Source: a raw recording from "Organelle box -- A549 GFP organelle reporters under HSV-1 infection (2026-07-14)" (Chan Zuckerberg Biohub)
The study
Live human A549 lung adenocarcinoma cells, each well carrying one GFP-tagged organelle marker, are left uninfected or infected with mCherry-tagged herpes simplex virus 1 at MOI 3 and imaged on a spinning-disk confocal.

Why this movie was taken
It is one of 18 uninfected control fields for this marker (wells A4 and B4; this one is B4), for comparison with 32 infected fields. Nobody chose it for what it shows. Four panels of one field: top left, GFP-tagged MAP1LC3B (autophagosome marker), a maximum projection that may not span the cells' whole depth; top right, label-free phase, one plane; bottom left, the virus's mCherry channel, one plane; bottom right, Hoechst (DNA), one plane. There are 7 frames, 3 h apart, from 0 to 18 h after virus was added to the infected wells. Scale 0.351 µm per pixel. Fluorescence is shown at fixed contrast with gamma 0.7, and the brightest parts can saturate. Bleaching, drift and focus are not corrected. Cells can move, divide or detach unseen between frames.

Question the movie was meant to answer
Without infection, how do the MAP1LC3B signal, the cells and their nuclei look over 18 h, and does anything change?

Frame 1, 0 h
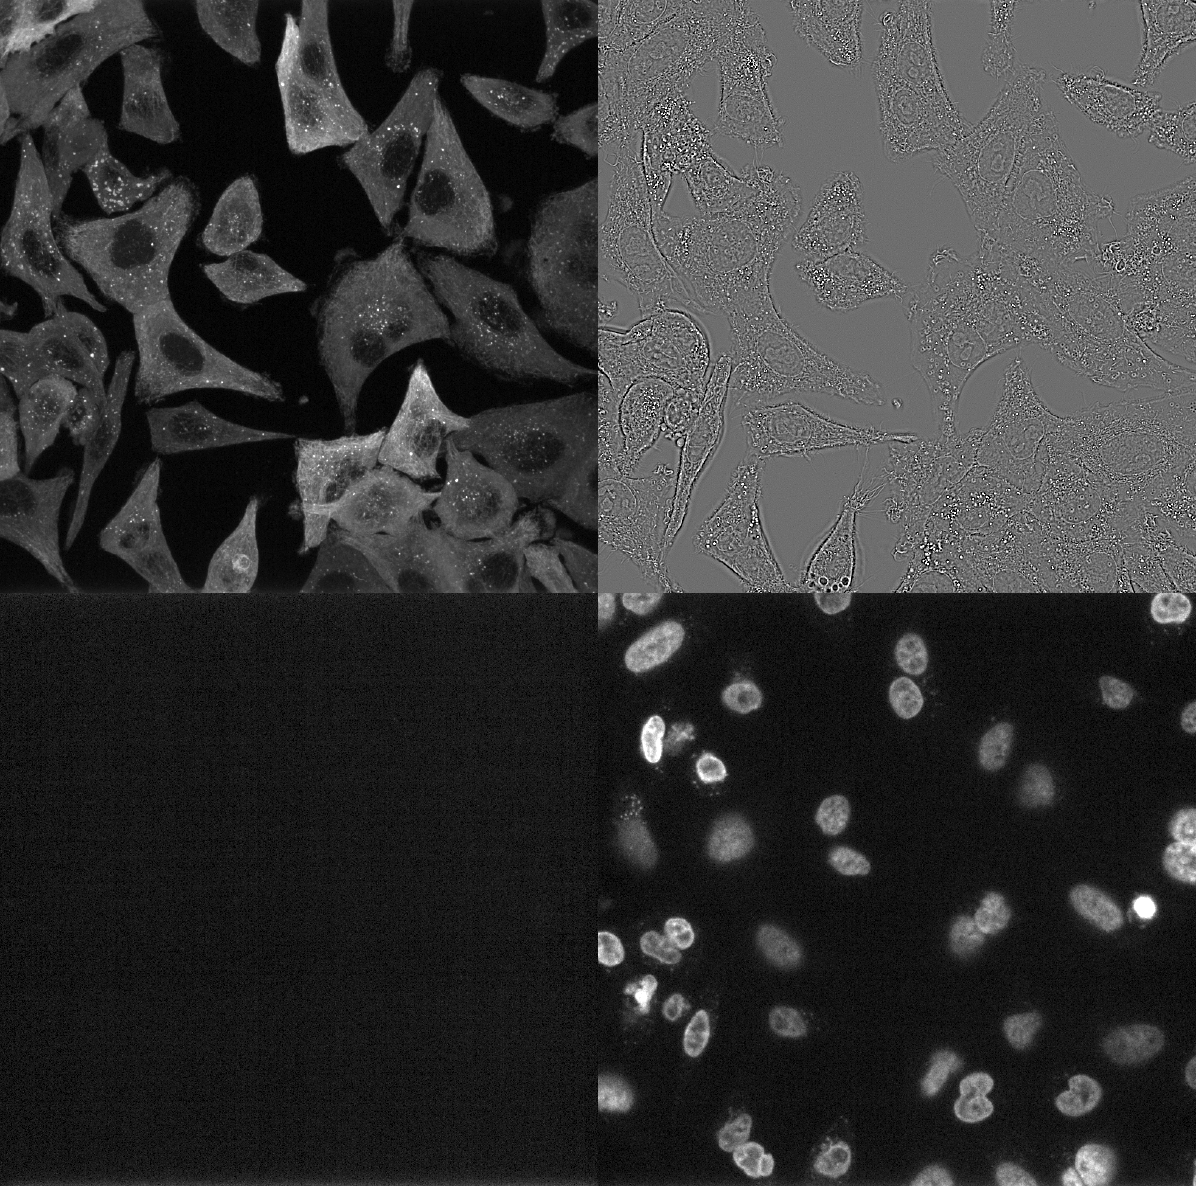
These A549 lung carcinoma cells are running autophagy at a modest resting level. MAP1LC3B exists as a soluble pool and as a lipid-linked form on autophagosome membranes. Here the tagged protein fills the cytoplasm as a diffuse haze dotted with small bright puncta, often near the nucleus, that are probably mostly autophagosomes. Puncta number reflects formation balanced against lysosomal clearance, where acidity is known to quench GFP, so a single frame cannot give flux. Overall signal differs between neighbours, probably through unequal expression, and most nuclei are darker than the cytoplasm. One cell near the lower edge holds large phase-visible vacuoles and, apart from them, a ring of LC3 about 5 µm wide. The ring lies over a round Hoechst-dark hole in that cell's nucleus, so it is probably a pocket of cytoplasm pressed into the nucleus or an intranuclear body, not one of the vacuoles.

The cells are spread and attached, in loose patches with open space for migration and division. Most nuclei show interphase chromatin, and several are lobed or closely paired, as one might expect in an aneuploid tumour line. A small, intensely Hoechst-bright round body is probably a dying, condensed nucleus. Two cells hold ragged chromatin, bright in one at mid-left and dim in one near the upper left. In both, LC3 is nearly as strong over the DNA as around it (about 0.9 of the surrounding level, against 0.3 to 0.4 for interphase neighbours), so each may be in an abnormal mitosis or dying. Faint Hoechst specks lie beside some nuclei, perhaps dye in lysosomes or mitochondrial DNA.

The mCherry channel is empty, as expected without virus. The coming 18 h will show how much LC3, shape and nuclei change on their own, the baseline for judging infection.

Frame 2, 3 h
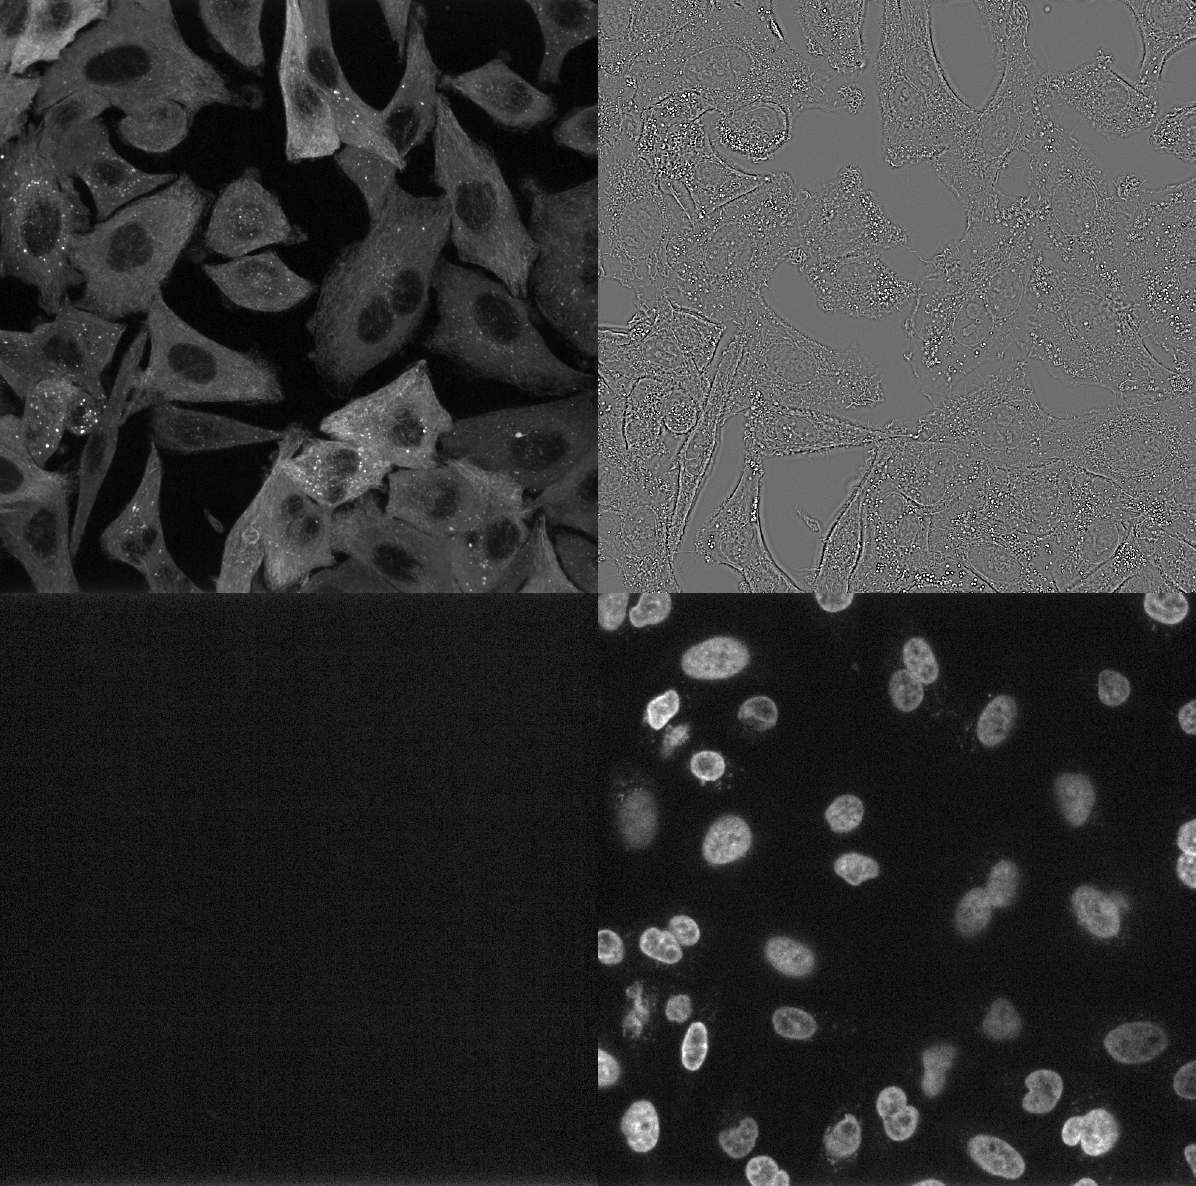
The cells are spreading and moving, and many now hold less LC3 in puncta. Cells cover about 74% of the field, up from 63%, while puncta per cell area fall by roughly 30%. The large cell with two nuclei shows this well: its central cluster of puncta has mostly gone, leaving a diffuse, finely streaked cytoplasm. Three other control fields, from both wells, fall by 17 to 25% over the same interval, which favours a shared response. Fewer autophagosomes may be forming, perhaps as cells recover from handling or a medium change, or clearance may be faster; flatter cells could contribute. The streaks may be LC3 along microtubules, which it is known to bind. The shift is not uniform, since a bright cell in the lower cluster still has abundant puncta, as does a small rounded cell at the left.

The LC3 ring persists over the Hoechst-dark hole in its nucleus, while its cell has elongated and its large vacuoles are no longer evident in phase. One cell near the upper left has rounded, but its nucleus stays in interphase. The compact Hoechst-bright body is no longer in focus, yet a faint DNA shadow and granular phase debris remain beside the same neighbour, so the dead remnant has probably only left the focal plane. The bright ragged nucleus at mid-left is dimmer and drawn out, but its cell has flattened, keeps many puncta and still does not exclude LC3 from the DNA, so death is not established. The upper-left ragged chromatin also remains free of LC3 exclusion.

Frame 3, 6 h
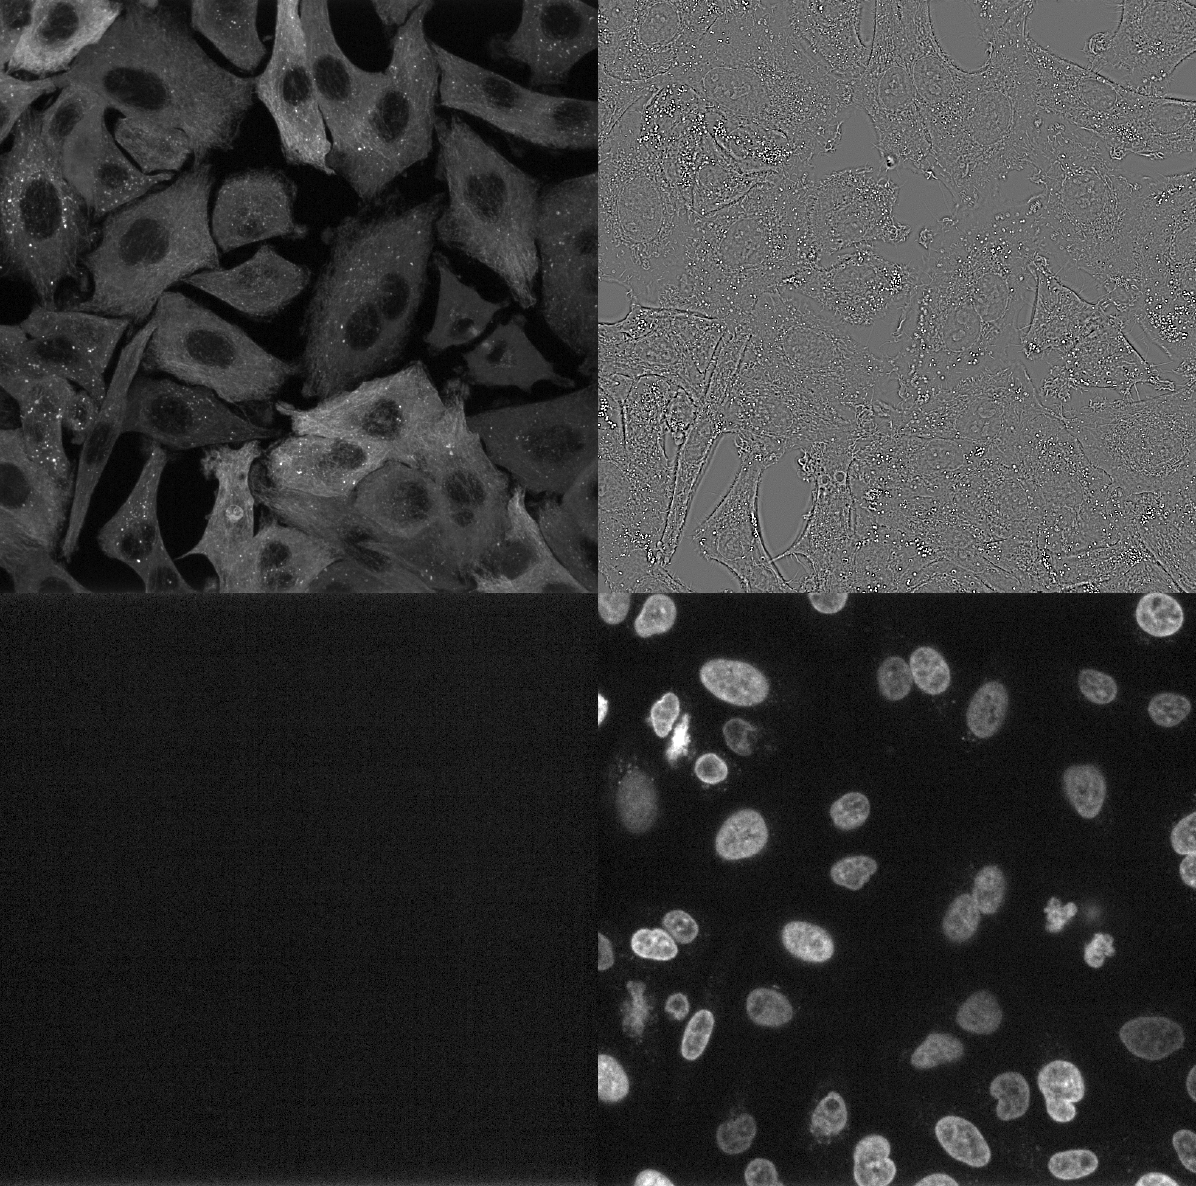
One cell has divided, and two others appear to have joined. The large cell beside the binucleate one had a single oval nucleus at 3 h, and two small angular cells now occupy its place. Mitosis itself fell between frames. Their small, lobed, dense nuclei suit early G1, before chromatin has fully decondensed. Both daughters are dim for LC3 with few puncta. The faint, blurred DNA body between them lies where the bright dead body was at 0 h and its shadow at 3 h, so it is probably that remnant out of focus and not a micronucleus.

Near the upper right, two cells that were separated by a cell-free gap at 3 h now form one continuous LC3-filled cytoplasm, with no boundary between nuclei about 26 µm apart. This looks like cell fusion, although close overlap or a hidden bridge between sisters is possible.

Puncta have thinned further in the bright lower-cluster cell and the binucleate cell, so the drift towards diffuse LC3 continues, although puncta persist in cells at the left. Cells are also spreading, narrowing the gaps. The rounded upper-left cell has flattened without dividing. The LC3 ring persists, and vacuoles are again visible in phase elsewhere in its cell.

The two ragged nuclei now differ. The mid-left one stays dim and drawn out. The upper-left one has become a bright, compact bar that LC3 still does not avoid, which could be a misshapen metaphase plate or dying chromatin.

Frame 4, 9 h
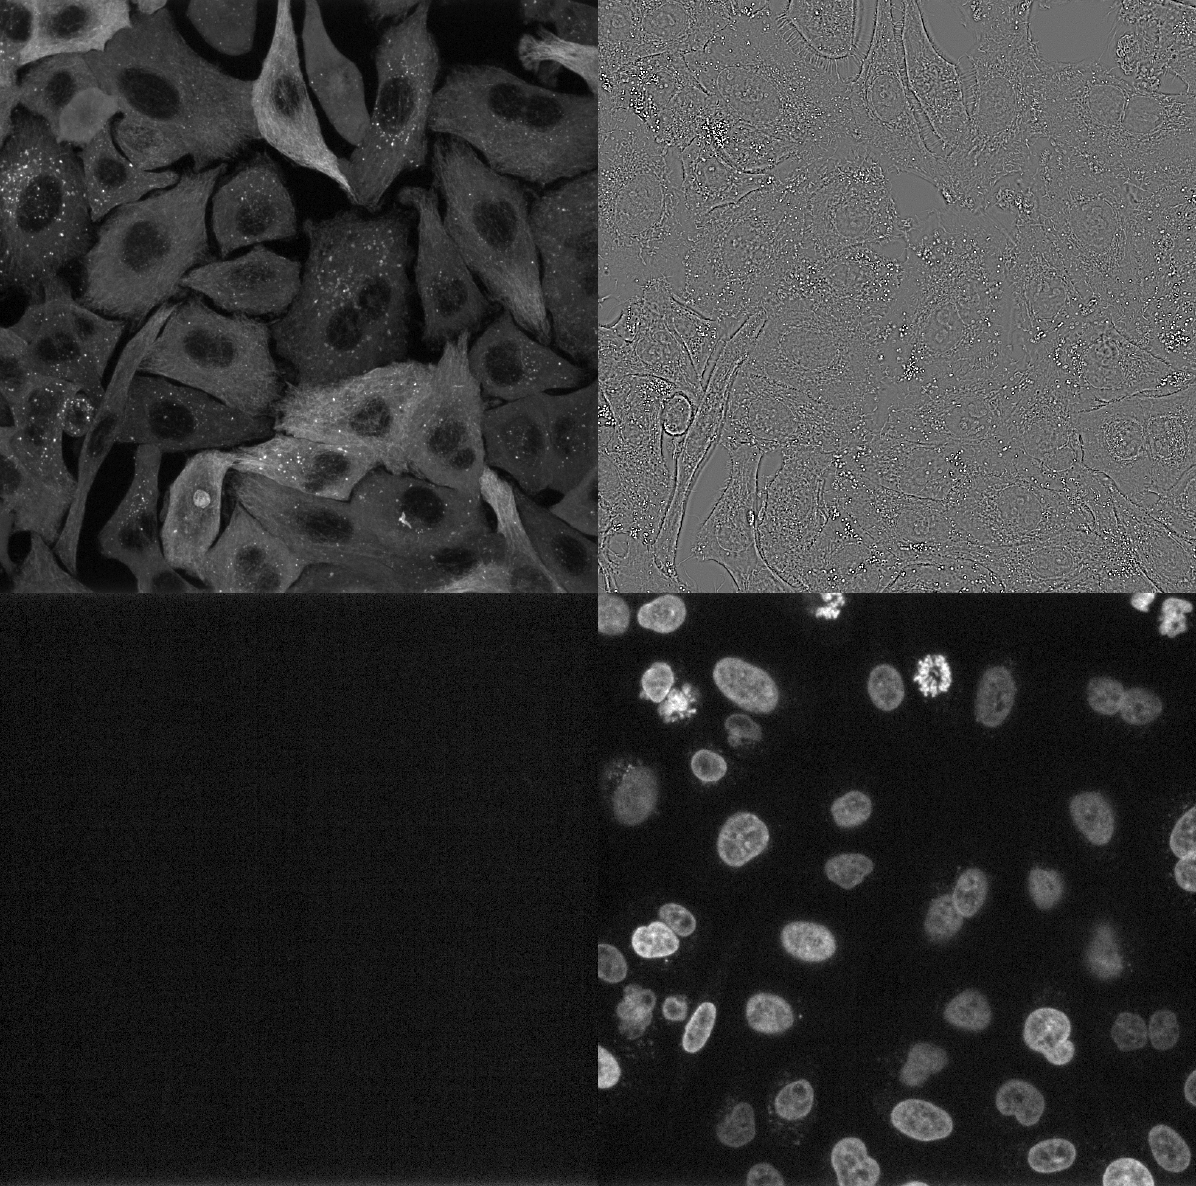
Proliferation is now the dominant change: control cells are dividing and going back into interphase. In the upper centre, one of two neighbouring nuclei has become a rosette of condensed chromosomes, and LC3 fills its cell without a dark nucleus, indicating prometaphase or early metaphase after envelope breakdown. Its cell remains elongated, with few puncta. Another condensed figure lies at the top edge. At the right, one large nucleus has been replaced by two small round nuclei, probably a completed division. The daughters from 6 h have smoother nuclei and larger, spreading cells, supporting G1 exit from mitosis. The two joined upper-right cells keep one cytoplasm, and their nuclei have moved together until they touch, which strengthens fusion.

LC3 puncta have stopped falling overall, and in the binucleate cell they have about doubled, while the puncta-rich upper-left cell holds about as many as at 6 h. Autophagosome formation may have risen or clearance slowed in individual cells. The LC3 ring now appears as a compact, bright body that fills the Hoechst-dark hole in the nucleus.

The ragged upper-left nucleus now shows chromosome-like projections in a compact cell. LC3 has not been excluded from it in any frame so far, so a mitosis stalled for 9 h is a serious alternative to death. The mid-left ragged nucleus has instead grown broader and lobed, and LC3 is beginning to be excluded from it, as if an envelope were re-forming without division.

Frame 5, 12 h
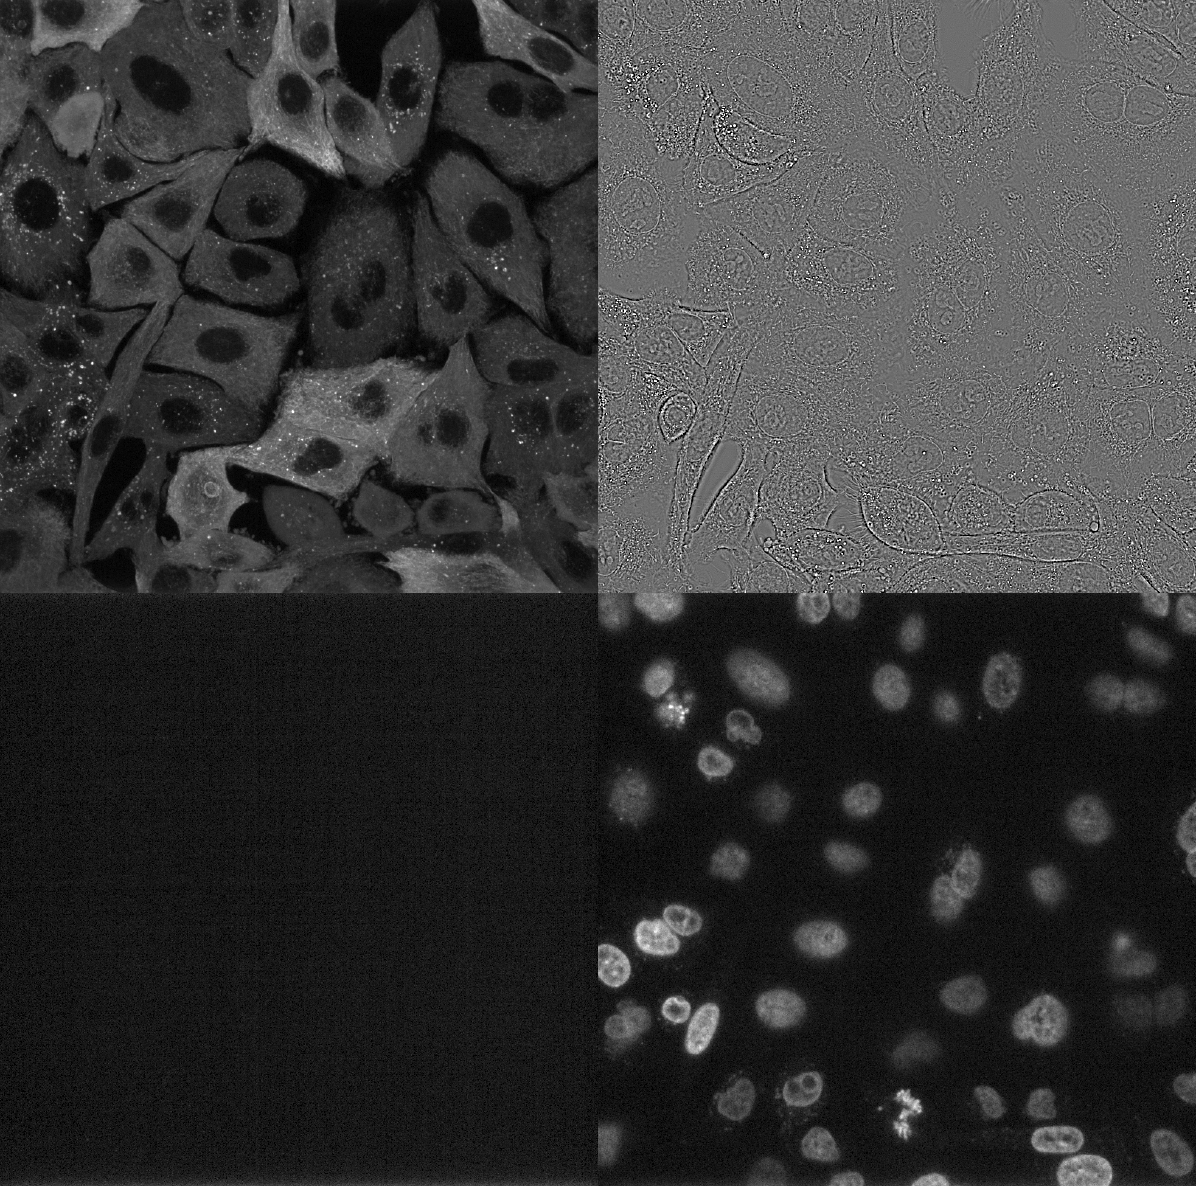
Proliferation continues, and mitosis itself looks quick. The 9 h rosette has resolved into two cells with small, smooth nuclei, so that cell went from condensed chromosomes to interphase daughters within 3 h. The condensed figure at the top edge has likewise given two interphase nuclei. A large cell left of centre divided entirely between frames: its single nucleus is now two, in two smaller cells. Near the lower edge, one cell has probably just become two small neighbours, while the cell beside them has entered mitosis, its chromosomes condensed and scattered and LC3 filling it without a dark nucleus. This fits prometaphase with chromosomes not yet aligned.

The ragged upper-left nucleus has instead broken into a smaller cluster of bright granules without yielding daughters, and LC3 still covers it. That weakens delayed normal mitosis and favours death, perhaps after a failed mitosis. The mid-left cell has taken another course: its DNA now forms large rounded lobes that exclude LC3 as strongly as interphase nuclei do, and it keeps many puncta. It has probably left mitosis without dividing. In drug-arrested cells, slippage and death are known as competing fates (PMC3006339).

LC3 puncta hold up or rise slightly across the layer. The upper-left and left cells stay rich, the binucleate cell keeps its gain and the upper lower-cluster bright cell has more. Nuclei look softer, so Hoechst focus may have shifted slightly. The LC3 body in the nuclear hole again appears as a ring.

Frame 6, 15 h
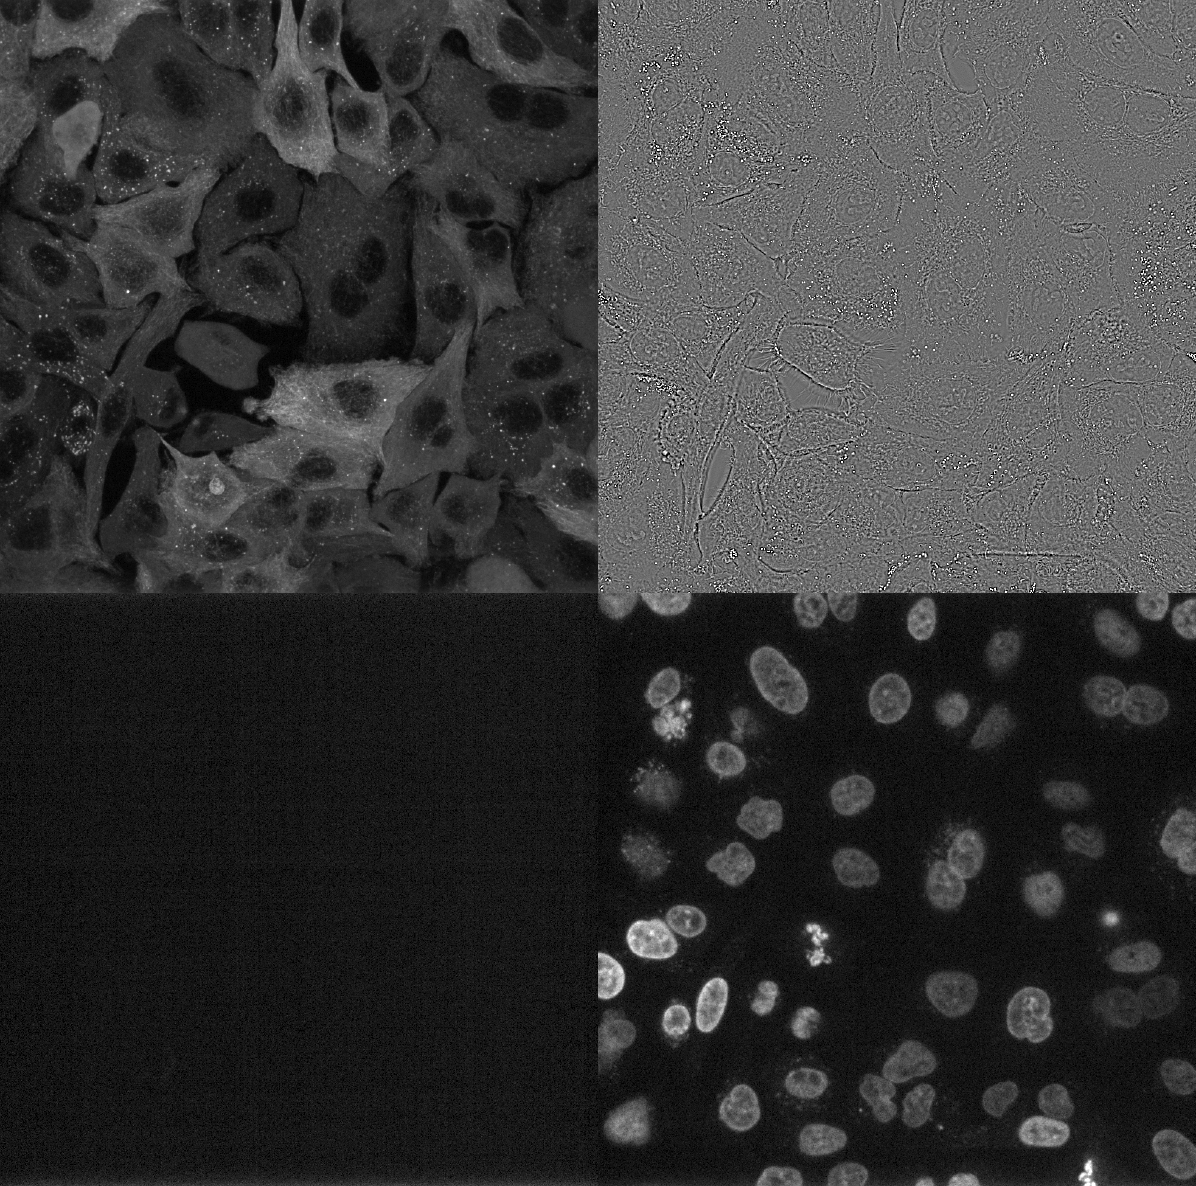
Division is now spreading across the control layer. The scattered-chromosome cell of 12 h near the lower edge has probably become two daughters with small interphase nuclei, so it finished mitosis within 3 h. The large puncta-rich cell at the upper left, one at the right, one left of centre and probably one in the upper centre each had one nucleus and now appear as two smaller cells. Beside the left-of-centre pair, a spread interphase cell has condensed its chromosomes, and LC3 fills it evenly, as expected after envelope breakdown. It has contracted, and with its newly divided neighbours has opened a cell-free gap. Another mitosis has begun at the bottom edge.

LC3 puncta are sparser in each upper-left daughter than in their parent, roughly 20 each against 46, so simple partitioning could account for most of it. Autophagosome formation is also known to be repressed during mitosis (PMC7138195). Puncta density has fallen across the layer too, though puncta remain plentiful in some non-dividing cells. The LC3 body in the nuclear hole is now granular and filled, so it may contain material or be sectioned differently. The granular upper-left nucleus persists without dividing and without excluding LC3, still favouring death or failed mitosis. A small dense DNA body is sharp again at the right, over granular phase debris, probably the remnant seen at 0 h returning towards focus.

